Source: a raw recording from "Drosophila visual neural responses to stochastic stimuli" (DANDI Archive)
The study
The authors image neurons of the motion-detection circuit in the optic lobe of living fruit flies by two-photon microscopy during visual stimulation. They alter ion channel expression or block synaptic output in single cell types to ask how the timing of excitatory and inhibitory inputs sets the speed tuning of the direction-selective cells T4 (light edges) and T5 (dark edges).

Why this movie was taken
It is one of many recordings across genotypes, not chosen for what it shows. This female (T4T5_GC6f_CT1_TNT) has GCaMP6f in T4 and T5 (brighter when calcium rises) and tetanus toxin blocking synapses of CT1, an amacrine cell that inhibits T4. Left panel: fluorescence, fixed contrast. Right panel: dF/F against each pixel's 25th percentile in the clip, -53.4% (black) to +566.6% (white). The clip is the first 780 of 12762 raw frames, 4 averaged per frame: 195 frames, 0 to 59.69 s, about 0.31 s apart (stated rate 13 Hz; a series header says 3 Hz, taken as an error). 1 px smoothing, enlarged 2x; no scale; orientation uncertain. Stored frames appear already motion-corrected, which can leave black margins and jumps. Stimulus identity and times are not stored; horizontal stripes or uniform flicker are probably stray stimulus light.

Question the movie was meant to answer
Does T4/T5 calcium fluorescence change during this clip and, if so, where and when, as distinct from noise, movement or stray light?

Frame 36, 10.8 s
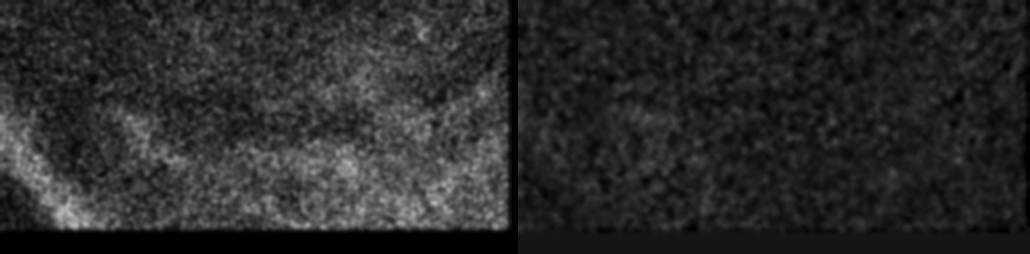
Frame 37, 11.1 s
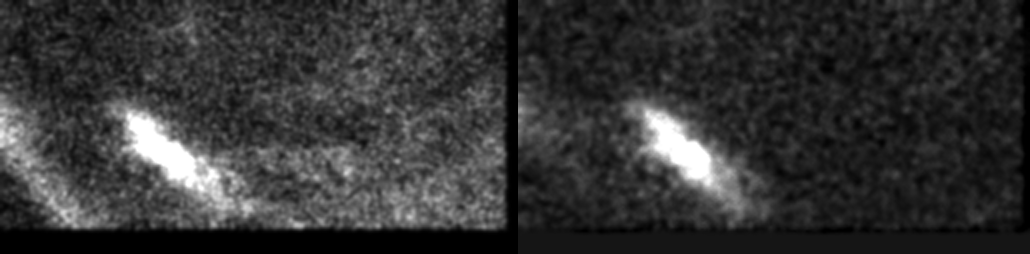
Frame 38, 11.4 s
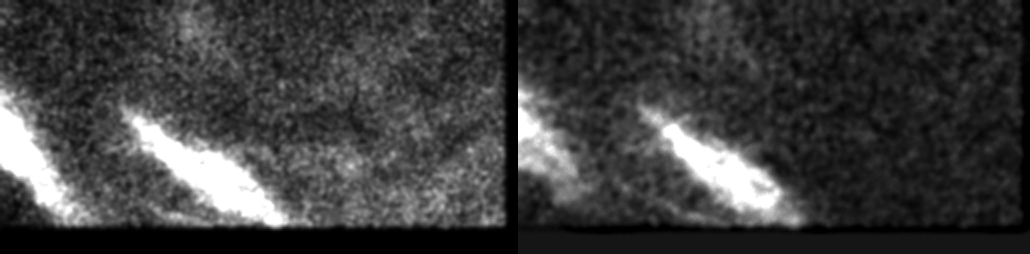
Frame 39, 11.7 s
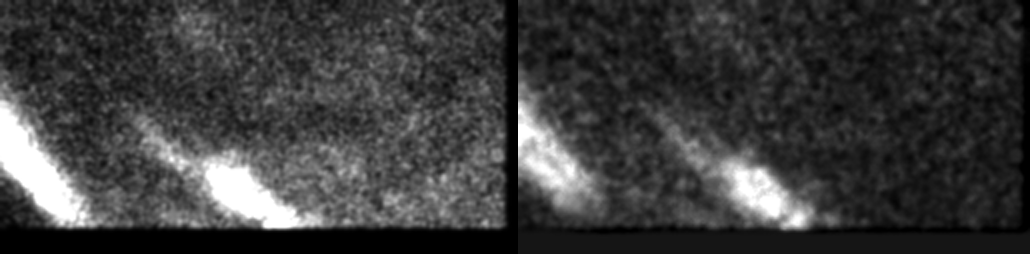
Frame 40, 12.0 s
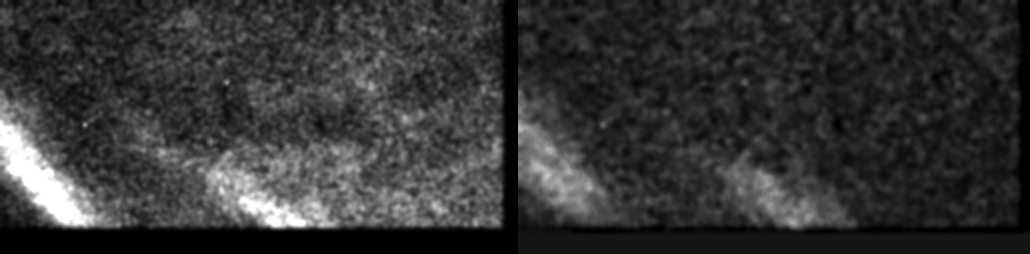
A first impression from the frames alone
The first rise in light drives a very large response, but the second rise and both falls drive none in the same structures. Seen: the strip and band reach about +450 to +550% during the first rise (about 10 to 13 s) and show no comparable response during the second rise (34.5 to 37 s) or the falls (22 to 25 s and 46.5 to 49.5 s). The strip stays faintly outlined, so loss of the plane is unlikely. Known: T4 prefers light edges and individual cells are direction selective. Inference: opposite motion could spare the strip, but a band holding dendrites of all directions should respond to both bright sweeps. Silence of the band therefore needs another cause, such as one-direction sampling, missed receptive fields, adaptation or an effect of CT1 block.

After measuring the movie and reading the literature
One big response that did not come back
In this one fly, two bands of motion-sensing nerve fibres lit up strongly once, as the screen first brightened; they stayed quiet on the second brightening, on both dimmings, and in the three frames where the first brightening probably came round again, so a simple preference for one direction is not shown.

The first reader was right about the pixels. During the first brightening the oblique strip and then the curved band fill with calcium signal, reaching about +320 to +540% with saturation, and activity runs along each structure within about half a second. At the second brightening a filter shaped like that event finds at most 4.4% of it, and neither dimming drives a comparable response; the largest later change, 11.9% in the upper band near 48 s, coincides with image shift. The strip was better outlined at the second brightening than before the event, so it had not left the plane.

The interpretation asked why a band holding dendrites of all directions ignores the second sweep. The control fly supplies missing stimulus information: activity crosses its lower band one way on the first brightening and the other way on the second, with comparable strength. The two brightenings are therefore, by inference, light edges moving in opposite directions. Whether the main movie's band is dendritic like the control's is untested.

The clip also contains a third brightening, which the reader did not use. In the control it repeats the first at 48.0 s, and 168 of 175 blocks that peaked in frames 37-39 respond again in frames 193-195. In the main movie the stray light puts the first-to-third lag at 46.5 to 48.3 s, so the same sweep should be returning in its last frames. Strip and band are silent: the upper strip is at -3, 8 and 11 units against 450, 437 and 164, and only 22 of 273 blocks exceed 30%, against 9 by chance.

If that alignment holds, direction preference alone does not explain the pattern, because the supposedly preferred sweep failed too. It is not even shown that light drove the single event; its travel and timing favour that. Evidence against my reading: doubling the 24.3 and 24.6 s half-cycle lags gives 48.6 to 49.2 s, which would leave one frame or none of the repeat; strip contrast had halved since just after the event. Direction selectivity, well documented in single layers (PMC5582866), remains the main rival.

A CT1 effect is not supported. One other CT1-block fly has large off-cycle band events, but the third answers both sweeps, a Mi1-Slo fly also repeats poorly, and there is one control. The source paper could not be opened. The remaining 11,982 raw frames would settle it: if strip and band answer the first sweep on later cycles, the reader's question returns; if not, this was an isolated event.

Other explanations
1) Ordinary direction selectivity (0.3): the strip is one lobula-plate layer preferring the first sweep, and the band is also a terminal layer or samples one subtype. For: control band activity runs -0.75 s per 100 px on the first rise and +0.68 on the second (|r| 0.99), so the sweeps are opposite. PMC5582866 gives layer selectivity about 0.8, so a null response about a tenth of preferred (ratio is my arithmetic). Sites in other4 favour one sweep. Against: predicts a response in the last frames, not seen if the cycle is about 48 s; the control's band, which I infer to be dendritic, answers both sweeps. That the main movie's band is dendritic is untested.
2) Plane or position drift (0.08). For: small sideways displacement about 7.7-19 s around the event; strip contrast is low and correlation 0.93 at the end. Against for the second rise: strip contrast exceeds that before the event, correlation 0.96.
3) Adaptation or rundown (0.07). For: response at the third rise is weak in the CT1-block flies on the block measure. Against: 24 s is long; the control recovers.
4) CT1 block (0.05): see novel case.
5) Stray light, saturation or display: rejected as cause; stray light rises about 20 units over a broad area, the event over 400 units locally.

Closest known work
Nearest opened: PMC5582866 (passages): T4/T5 layers have direction selectivity about 0.8 for gratings and about the same for ON and OFF edges. Same cells and kind of stimulus, but averaged and without CT1 block. What is left beyond it is only one event failing to recur, which is not a general result.
PMC5047565 (opened, passages): T4/T5 terminals activated in layers by direction; some regions answer one diagonal only. PMC13211874 (opened, passages): blocking C2/C3 alters T4/T5 direction selectivity; a different cell, and C2 block raises null responses. PMC8371135 (opened, passages): CT1 and Tm9 carry ON information to T5; Tm9 receptive-field variability transfers to T5; no CT1-toxin repeatability in the passages seen. PMC3012687 (abstract opening only): intrinsic activity in the fly brain; not T4/T5 imaging. PMC9474608 not readable.

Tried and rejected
Repeated frames: none. Excerpting and processing: four-frame averaging, the 25th-percentile baseline and 1 px smoothing cannot make a travelling event seen in the raw-intensity panel, nor hide one of 1.5 s; but the 60 s excerpt does limit the data to one event and cuts the repeat after about three frames, so 'only once' holds for the excerpt alone. A single optical plane could miss activity elsewhere. Frame registration failed on a keyword in a check and was redone; a print error stopped a check after the latency results, rerun in a check. Light-lag fits for other3 and the control in a check were contaminated by activity or motion and are not used (45.9 s control, 49.9 s other3); other2's light gives 48.3 s. ROI 3 of other2 is on a motion margin and ignored. Even in the control, by a stricter measure, only 64% of early blocks exceed half their first peak at the third rise. Silence to falls is unremarkable: the control band is also weak there except at its left end. Searches on CT1 block, T4/T5 variability and spontaneous activity found no direct match.

